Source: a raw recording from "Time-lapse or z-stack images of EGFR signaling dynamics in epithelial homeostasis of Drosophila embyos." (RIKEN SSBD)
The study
Confocal time-lapses of Drosophila embryos from about stage 10-12 onward, made to ask how EGFR-ERK signalling and contact with the vitelline membrane bear on epithelial integrity. Control and zygotic Egfr[f24] mutant embryos were filmed intact or after infrared laser wounding, and mutant tissue also as cultured fragments.

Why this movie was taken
It is one of the fragment recordings, showing mutant tissue without the vitelline membrane. The fragment came from a stage 11-12 Egfr[f24] embryo and was cultured in Schneider's medium with 10% serum on poly-L-lysine glass, epidermal apical side towards the glass; imaging began within 1 h of dissection. No wound is mentioned. Top panel (grey): Par6-GFP, marking apical epithelial cell junctions. Bottom panel: same field, Par6-GFP green, histone-RFP (chromatin) magenta. Both are maximum projections of 48 planes 0.5 µm apart, so depth is lost. 0.375 µm/pixel, field about 240 µm wide. 97 frames, one every 5 min, 0 to 481 min; 0 is the first frame, not a developmental stage. Fifteen wholly black frames are missing files. Lightly smoothed, fixed contrast, no bleaching or drift correction.

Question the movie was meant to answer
How do the junctions, nuclei and overall tissue organisation of an EGFR mutant fragment behave over hours in culture without the vitelline membrane?

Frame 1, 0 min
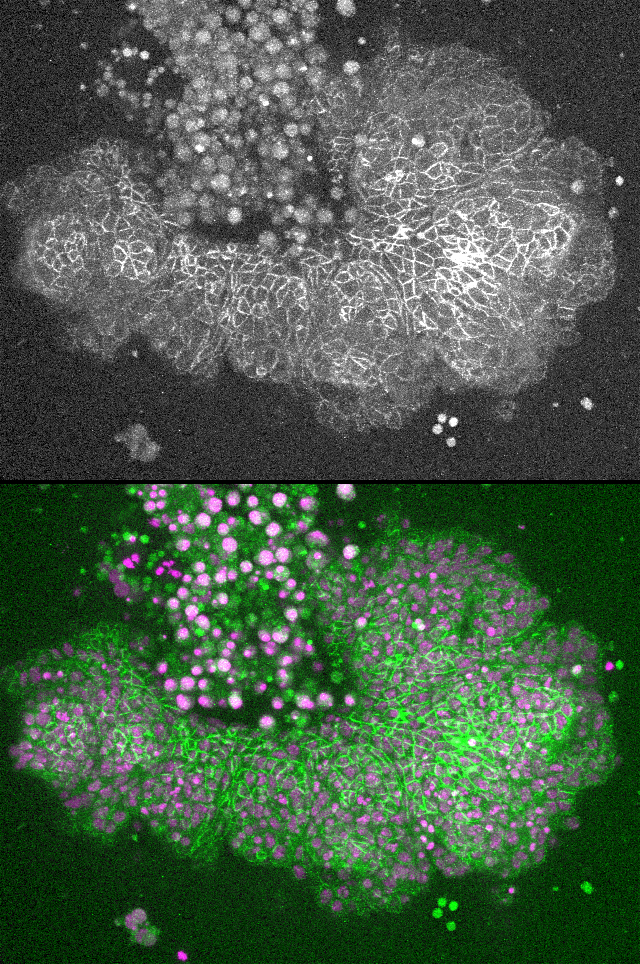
This is a piece of embryonic epidermis, a single-layered epithelium whose cells are joined near their apical ends by belts of adherens junctions. Par6, which works with aPKC to maintain apical identity, marks these borders; histone-RFP marks chromatin. In the intact embryo, the apical surface faces the vitelline membrane. In other work, EGFR–ERK signalling supports epidermal cell survival, partly by restraining the pro-apoptotic protein Hid. This tissue lacks zygotic EGFR function, and dissection has also removed the membrane, so the culture tests whether the sheet can stay cohesive without either.

At the start, the epithelium is still organised. Par6 outlines continuous cell networks over much of the fragment, and most nuclei are rounded and evenly stained. The scalloped margin probably reflects segmental bulges, with narrow, aligned cells between some of them suggesting furrows. Par6 borders crowd together in the broader lobe, consistent with apical constriction or folding, although projection could also stack borders from different depths.

The loose spheres beside the sheet, bright in both channels and without junctions, are probably autofluorescent yolk. Compact, intensely histone-positive clumps nearby and scattered in the tissue suggest some dying cells, though condensed mitotic chromatin could account for some. One frame cannot separate mutant effects from dissection damage.

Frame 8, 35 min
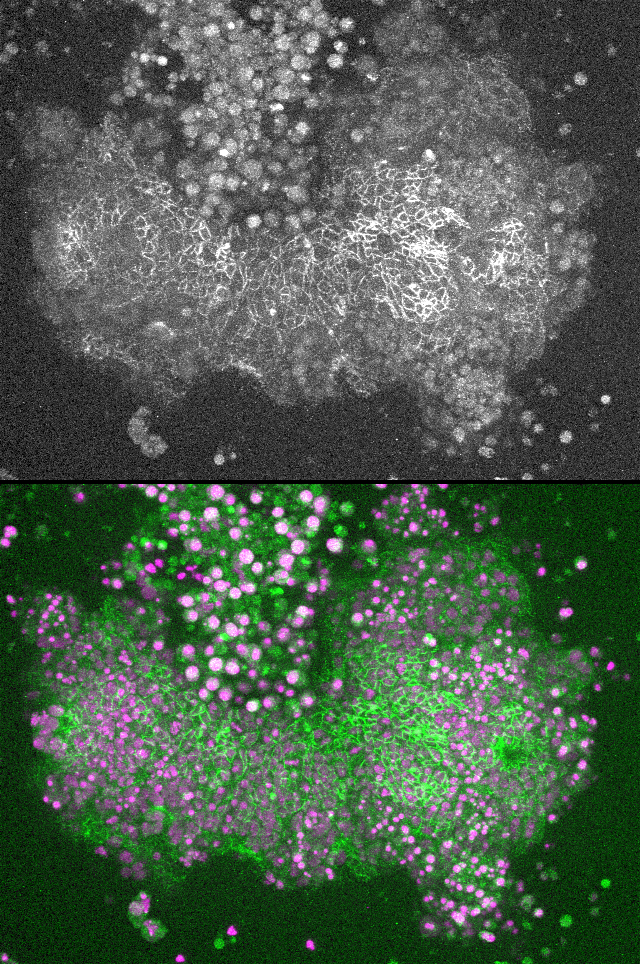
The epithelium is pulling together and losing cells at the same time. The segment-like bulges flatten, the furrows between them fade and the fragment narrows slightly, consistent with actomyosin tension acting on a sheet freed from its normal attachments, though settling on the glass could contribute.

Cells round up at two kinds of site. From about 5-10 min, cells with small, intensely histone-positive nuclei emerge from the margin of the broader lobe and form a loose cluster without a Par6 network. From about 20 min, a second patch appears within that lobe's outline, where Par6 borders fade and rounded cells lie over the sheet by 35 min. This suggests cells leave through the apical surface as well as at cut edges. A sister mutant fragment filmed with a depth section later shows single rounded cells on the glass-facing, apical side of an intact Par6-lined epithelium. Compact nuclei fit apoptosis, but do not prove it; some could be haemocytes or internal cells.

Par6 borders fade in the outer lobes but persist as closed, small polygons in the centre. Near the tip of the broader lobe, a Par6-rich, nucleus-free pit that was already present at the start narrows and stays, probably an existing fold or invagination. Without a control fragment, loss of EGFR cannot be separated from culture damage.

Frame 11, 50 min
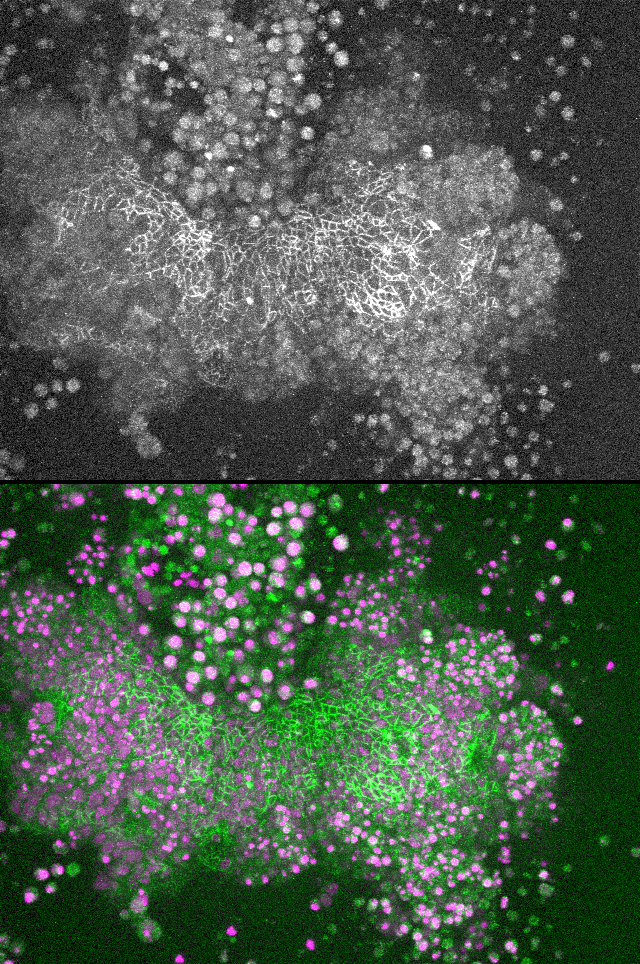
The junction-bearing epithelium is condensing into a narrower band next to the yolk, while rounded cells build up around and over it. In the broader lobe, the thin outer flap with a faint Par6 network retracts or sinks from view, mostly by 45 min. Two rounded mounds of cells with small, bright nuclei grow there: one from the patch that had already appeared over the sheet, the other at the lobe's tip. The neighbouring loose cluster spreads and sheds single cells. The opposite lobe spreads outward, its outer Par6 network thinning, so the whole fragment is not simply shrinking as I suggested.

Recoil of a tense sheet would explain the retraction. The mounds are more likely to be cells leaving the sheet, since one began inside its outline where borders had faded, though deeper cells pushed out at the free edge could add to them. Nuclei grow more compact and brighter as a population, but they look round rather than fragmented and the mounds hold together, so widespread apoptosis is less certain than I implied.

The central cells keep closed Par6 outlines, so they remain connected. The pit near the tip lengthens and becomes less compact, which fits a shifting fold better than a steadily closing pit.

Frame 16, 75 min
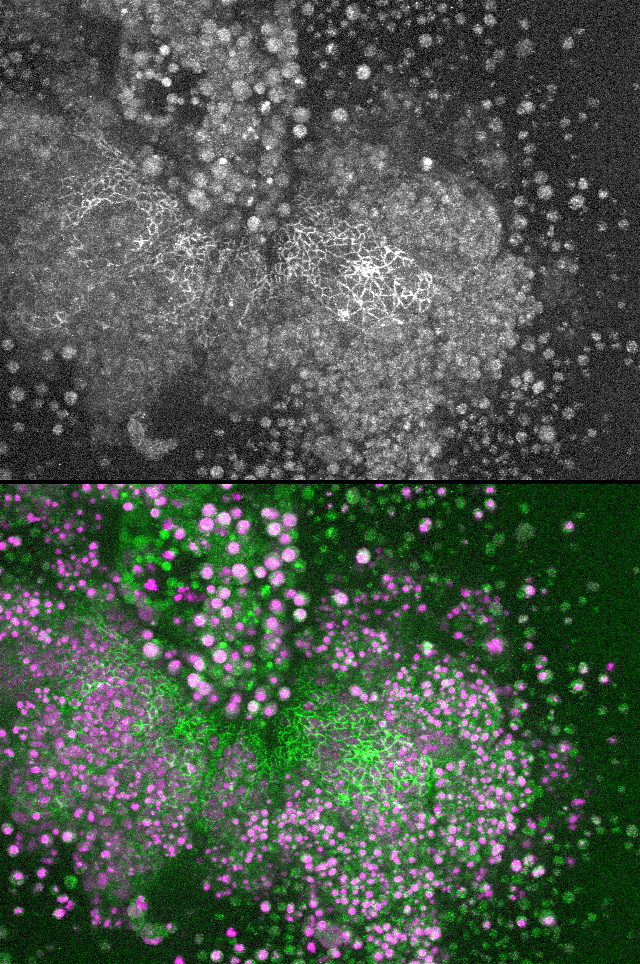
The Par6-bearing epithelium is separating into two contracting islands as rounded cells close around it. In the broader lobe, the outermost Par6 patch, which held the pit, is drawn inward and joins the main network by about 60 min. Within that network, at a site separate from the pit, borders converge from about 55 min on a compact, star-like focus that persists to 75 min, while a neighbouring ring of cells shrinks to a small spot. This gathering fits actomyosin-driven apical constriction or infolding.

Between the islands, beside the yolk, the once-continuous network thins into streaks radiating from the yolk edge, with few nuclei in view beneath them. The sheet is probably sloping away from the glass there, carrying its nuclei below the imaged depth, though stretching could also contribute. Par6 also becomes sparser in the opposite lobe.

The two mounds meanwhile merge with each other and with the adjoining cell mass into one rounded cap around the Par6 island. Weakly attached cells probably still adhere and minimise exposed surface, even without visible Par6 belts. More loose round cells collect outside, especially from 65 min, so shedding continues, but their mostly round nuclei do not establish apoptosis.

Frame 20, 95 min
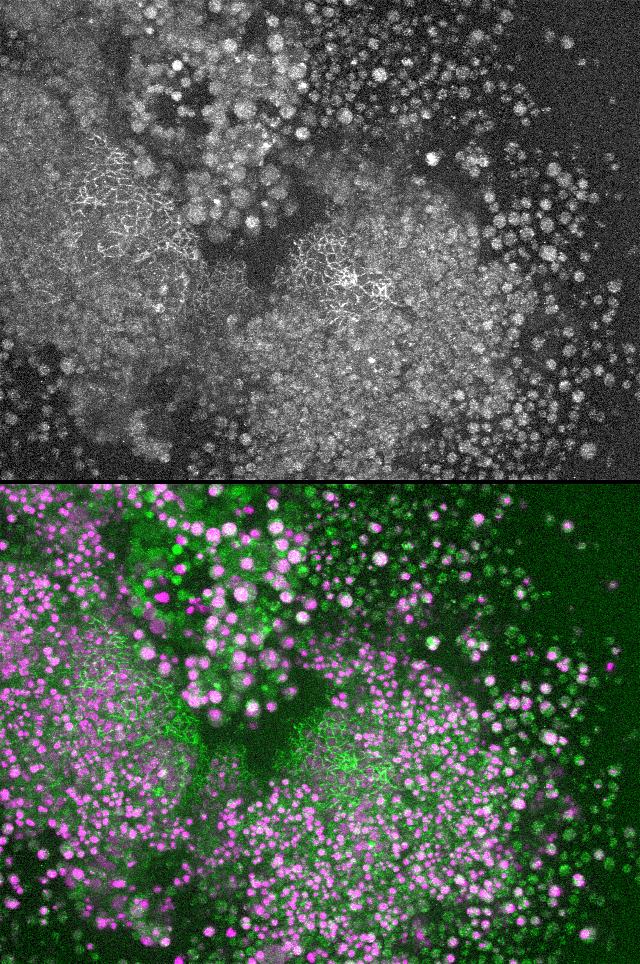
The two epithelial islands are pulling away from each other and from the yolk, and the broader lobe's island is still contracting. The slit beside the yolk widens into a notch with almost no nuclei or Par6 borders, most clearly between 85 and 95 min. A Par6 network without visible nuclei lines its rim, as expected where an epithelium slopes steeply away from the glass. A sister mutant fragment filmed with a depth section has similar dark gaps above a Par6-lined sheet that has dropped tens of micrometres from the glass. The notch is therefore more likely a place where the sheet has sunk out of the imaged depth than a tear, although this projection cannot exclude tearing. Tissue with faint Par6 still bridges the islands on the side away from the yolk.

In the broader lobe, the outermost Par6-outlined cells move inward, become a few small, bright rings by 85 min, then merge into short streaks beside the focus. Apical constriction or infolding would probably do this, while round-nucleus cells close in around the shrinking network. The opposite island keeps an open polygonal mesh, but its lobe now shows many more compact, round nuclei, so rounding up is no longer mainly confined to the broader lobe. Loose cells also accumulate beside the yolk, consistent with continued shedding; their fate remains unclear.

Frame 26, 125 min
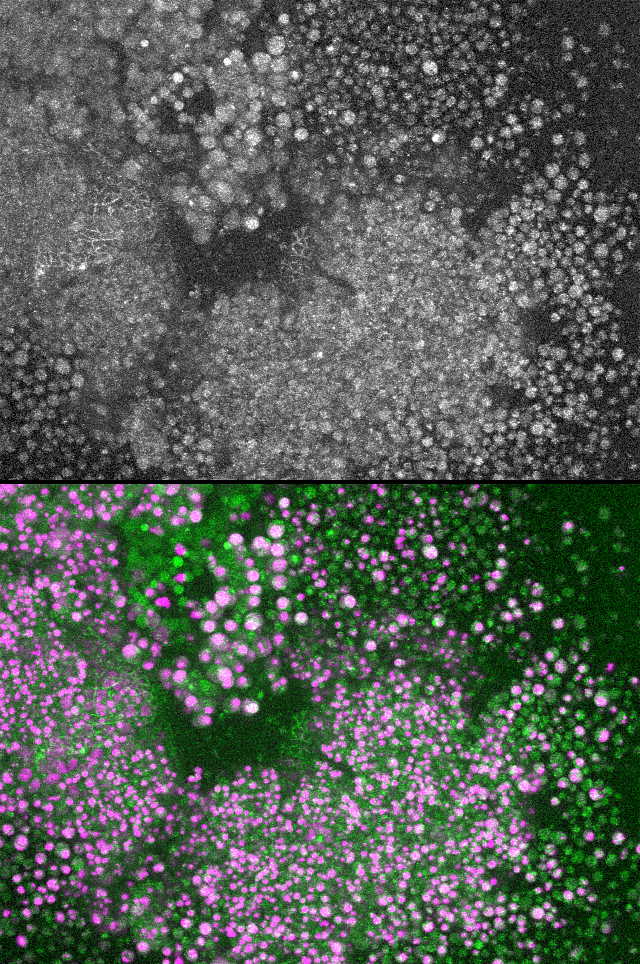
The Par6-bearing epithelium is disappearing from view in both lobes, fastest in the broader one. There the star-like focus and outer streaks are still distinct at 105 min but gone by 110 min, and the remaining network shrinks to a few polygonal cells at the notch edge by 125 min, as round-nucleus cells occupy the space it leaves. These last cells keep open outlines, so apical constriction alone, which I favoured earlier, does not explain the loss. Burial under rounded cells is the better explanation: in a sister mutant fragment with a depth section, rounded cells form a layer within a few micrometres of the glass while a Par6-lined epithelium persists beneath or beside them, more than 10 µm deeper. Junction disassembly could still add to the loss.

The opposite island shrinks more slowly, mainly from 115 min, to a small mesh and a row of bright Par6 fragments along its edge. Meanwhile the notch widens and the Par6 network bridging the lobes is lost, leaving it bordered by rounded cells. Loose cells keep accumulating outside, and a narrow cleft opens beside the remnant by 120 min. Nuclei remain mostly round, so rounding and dispersal are clearer than death.

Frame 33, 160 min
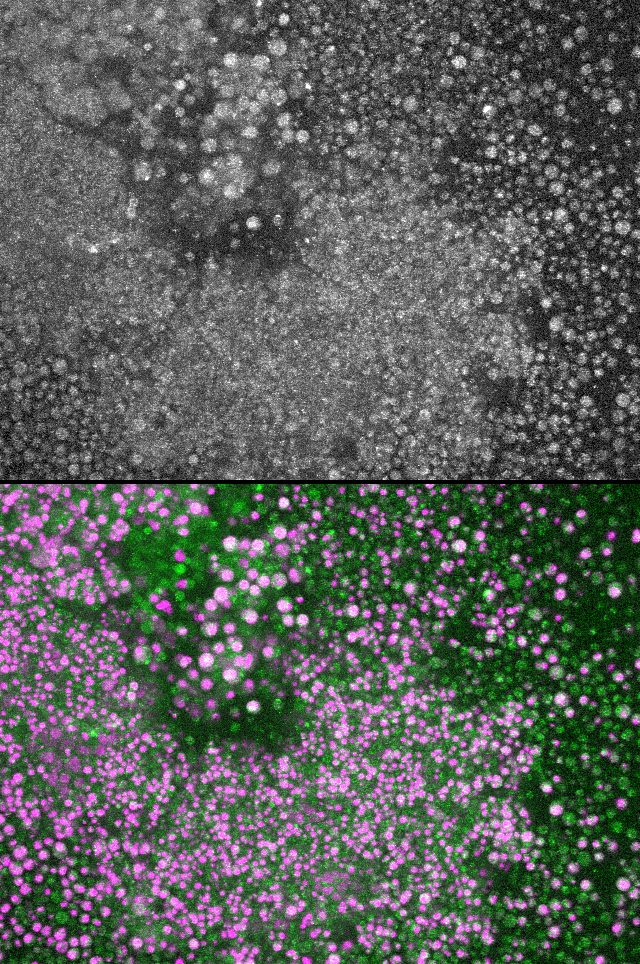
The fragment has now lost nearly all of its visible epithelial junctions and become a carpet of rounded cells. The last Par6-outlined cells at the notch edge vanish by about 135 min as round nuclei fill their place. In the opposite lobe, the open mesh fades largely in place by 140 min, while the bright Par6 fragments along its edge join into a short streak. The streak is strongest at about 145 min, then loses about half its extent and remains as a faint line at 160 min. Joining before loss suggests constriction or folding along that edge; the mesh beside it, whose polygons stay open as they dim, fits burial beneath rounded cells better, although junction disassembly cannot be excluded.

Meanwhile, the groove between the lobes fills with cells, the cleft beside the remnant closes, and the notch narrows as cells or yolk spheres enter it. Loosely adherent cells are probably settling and spreading over the glass, closing gaps without rebuilding a Par6 network. More single cells scatter outside, while most nuclei remain round, leaving viability unresolved.

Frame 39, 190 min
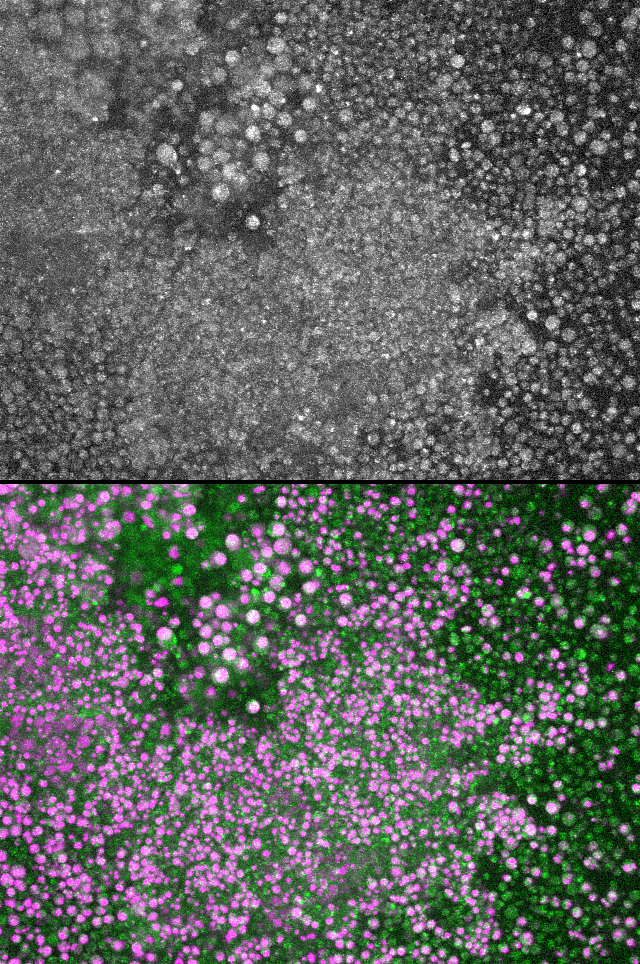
The rounded cells are still redistributing, and no epithelium re-forms. Along the shoulder beside the yolk, the cell carpet gradually becomes denser and extends into sparser ground, while its flank encroaches on the notch, narrowing it further. Toward the outside, the compact cluster at the margin loosens and sends cells into the surrounding space. Spreading and cell shedding therefore go on together, as expected if cells hold one another too weakly to keep a sheet or a sharp edge. Settling, pushing by the mass behind and active crawling could all contribute.

The last Par6 streak in the opposite lobe thins to a faint trace. Around it, histone signal becomes hazier and individual nuclei harder to resolve, which weakly favours tissue buried or lifted away there, though dying cells could also look blurred. Elsewhere nuclei stay round and discrete, without obvious fragmentation. Small Par6-GFP-positive bodies lacking clear histone lie among the scattered cells; these may be cell fragments, so some death remains possible.

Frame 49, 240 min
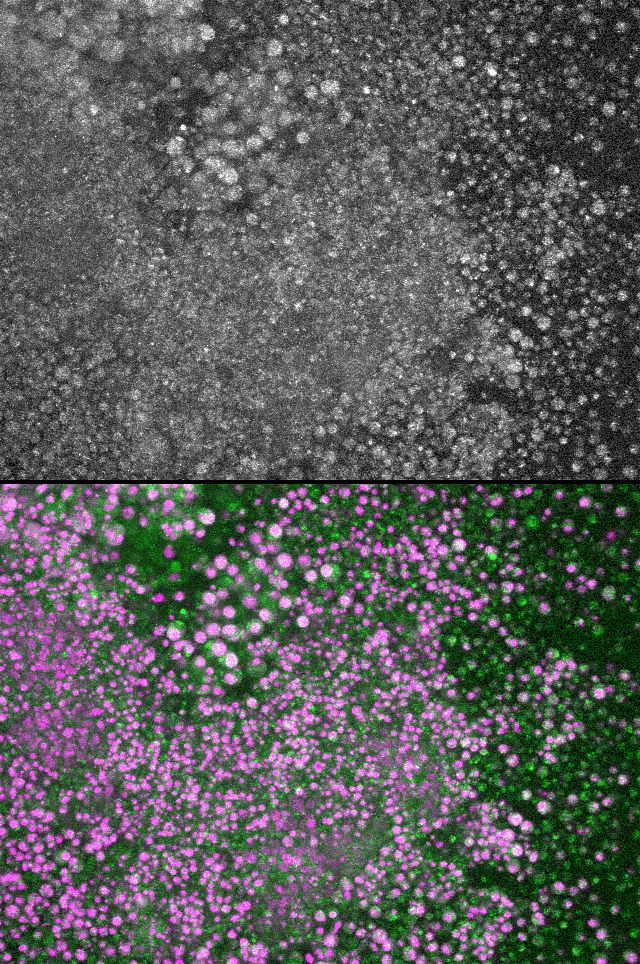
The mutant fragment remains a junctionless carpet of rounded cells, now redistributing slowly. Cells close in on the base and flank of the notch, which shrinks further by 240 min as the yolk spheres crowd into what remains. The opposite lobe's last Par6 trace disappears, and no new belts form where cells press together, so closer packing alone does not restore an epithelium here.

Hazy histone signal spreads in the opposite lobe, and weaker patches develop within the broader lobe's carpet, clearest by 240 min. Blurring over still-dense tissue probably means cells have piled up or moved beyond sharp imaging depth, but its spread makes chromatin breakdown in dying cells harder to dismiss than I implied.

At the outer margin, clusters loosen and shift, yet the sparse zone does not steadily fill, so outward spreading appears to have slowed. Small Par6-GFP-positive bodies without clear histone persist there, consistent with cell fragments. Most resolvable nuclei remain round, leaving the extent of death uncertain.

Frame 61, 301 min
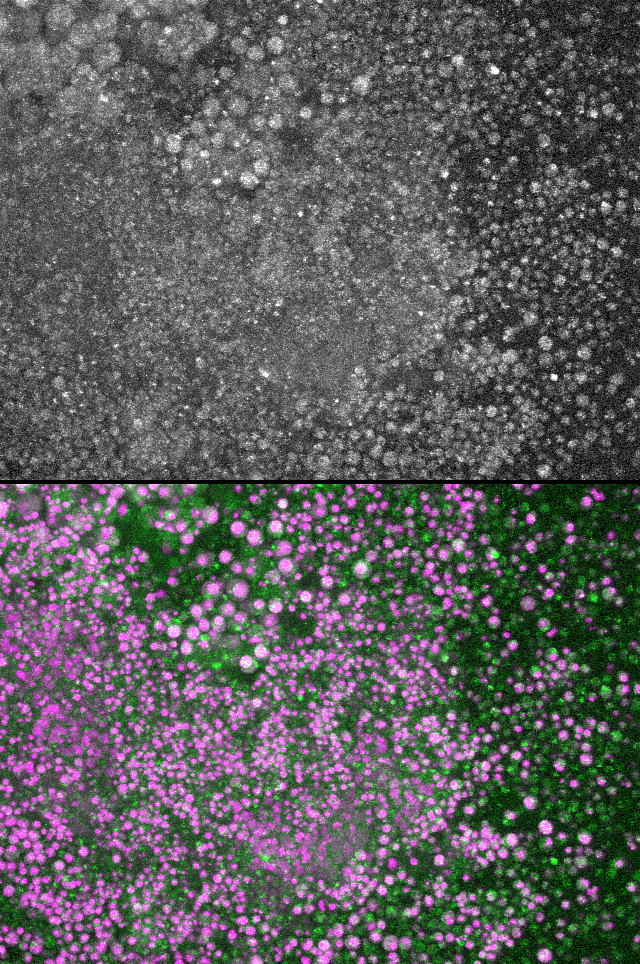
The mutant fragment is now close to a standstill: its rounded cells jostle and resettle locally, but the carpet's outer edge hardly advances and no Par6 belts return. Cells fill the last sparse ground at the base of the notch, while a small nucleus-poor gap opens between the carpet and the yolk spheres from about 271 min and persists. The carpet therefore does not close every space, probably because local cell and yolk movements now matter more than coordinated spreading.

Outside, the remaining clumps loosen into more evenly scattered cells, consistent with weak adhesion and passive settling or drift.

The hazy histone patches in both lobes persist in roughly the same places instead of spreading steadily, which favours piled-up or out-of-depth cells over the advancing chromatin breakdown I raised earlier. Most resolvable nuclei remain compact and round, but without a viability marker, inactive and dying cells cannot be separated.

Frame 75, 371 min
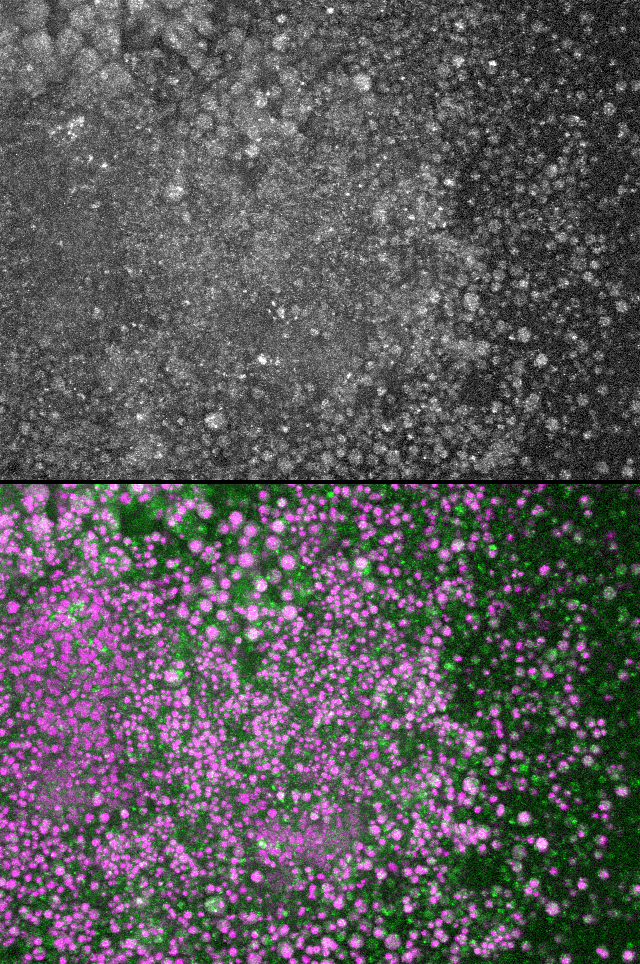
Part of the opposite lobe is reorganising: a small Par6-rich structure reappears close to where the epithelial mesh and its last streak had been lost. Scattered dots rise above background from about 320 min, streaks are distinct by 336 min, and the cluster spreads further by 371 min, too fragmentary to be a restored junctional belt. Around it, the hazy histone signal gives way to crowded, separately resolved nuclei, although haze remains lower in that lobe and in the broader lobe.

Junction-bearing tissue that had been buried has probably moved back into imaging depth as the cells over it shifted. A sister mutant fragment with a depth section makes this plausible, because Par6-lined epithelium persists there well below the rounded cells. The sharpening nuclei also argue against chromatin breakdown in this area. Local Par6 reassembly, or clumped Par6-positive debris, could look similar. My description of the haze as staying in place now needs qualifying.

In the broader lobe, a compact Par6 spot beside the haze, distinct since about 290 min, brightens. Elsewhere, the notch's nucleus-poor gap shifts and shrinks, while the far outer zone thins as loose cells drift away or out of depth. No continuous epithelium returns.

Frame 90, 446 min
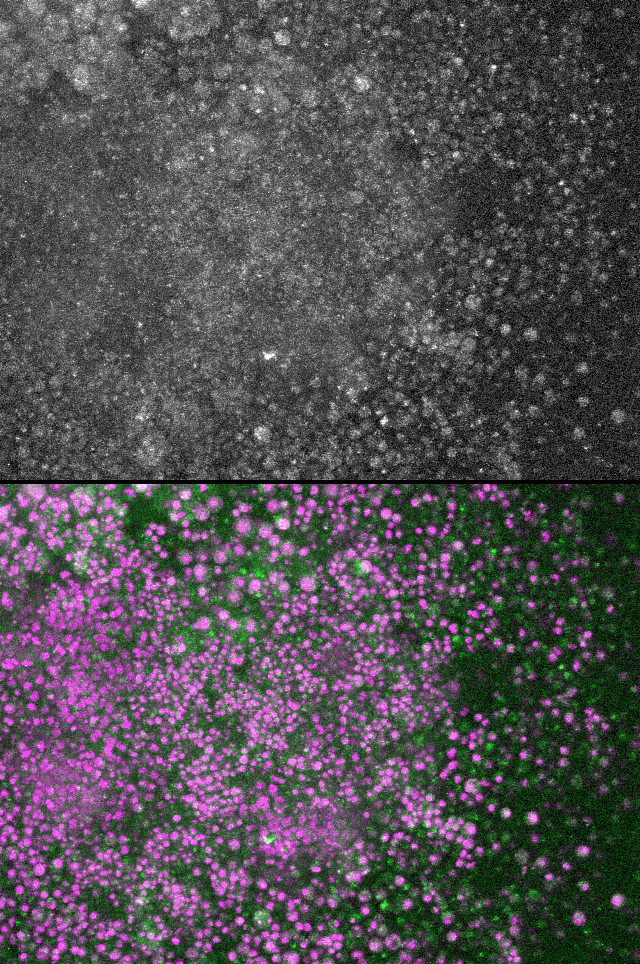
The mutant fragment stays a loosely packed carpet of rounded cells, and the Par6-rich structure that resurfaced in the opposite lobe does not grow into a junctional network. Its streaks and dots are at their broadest about 381 min, weaken from about 396 min and are essentially gone by 446 min. A live epithelial remnant rebuilding its belts should have extended or linked up, so Par6 reassembly now looks less likely. Tissue sinking again out of imaging depth, or junction fragments breaking down, would both fit; the fading alone does not decide between them.

In the broader lobe, by contrast, the compact Par6-rich spot beside the hazy patch persists. Because it appeared long after the network there was lost, it is not a remnant that simply stayed in view: a folded piece of buried junction may have come into depth, or Par6 may have aggregated in dying or rounded cells. A further hazy histone patch appears near the yolk by 446 min, consistent with more cells piling up or lifting away, though chromatin breakdown is possible. Cells and yolk spheres fill the notch's last gap, while the outer zone remains sparse, without renewed spreading.

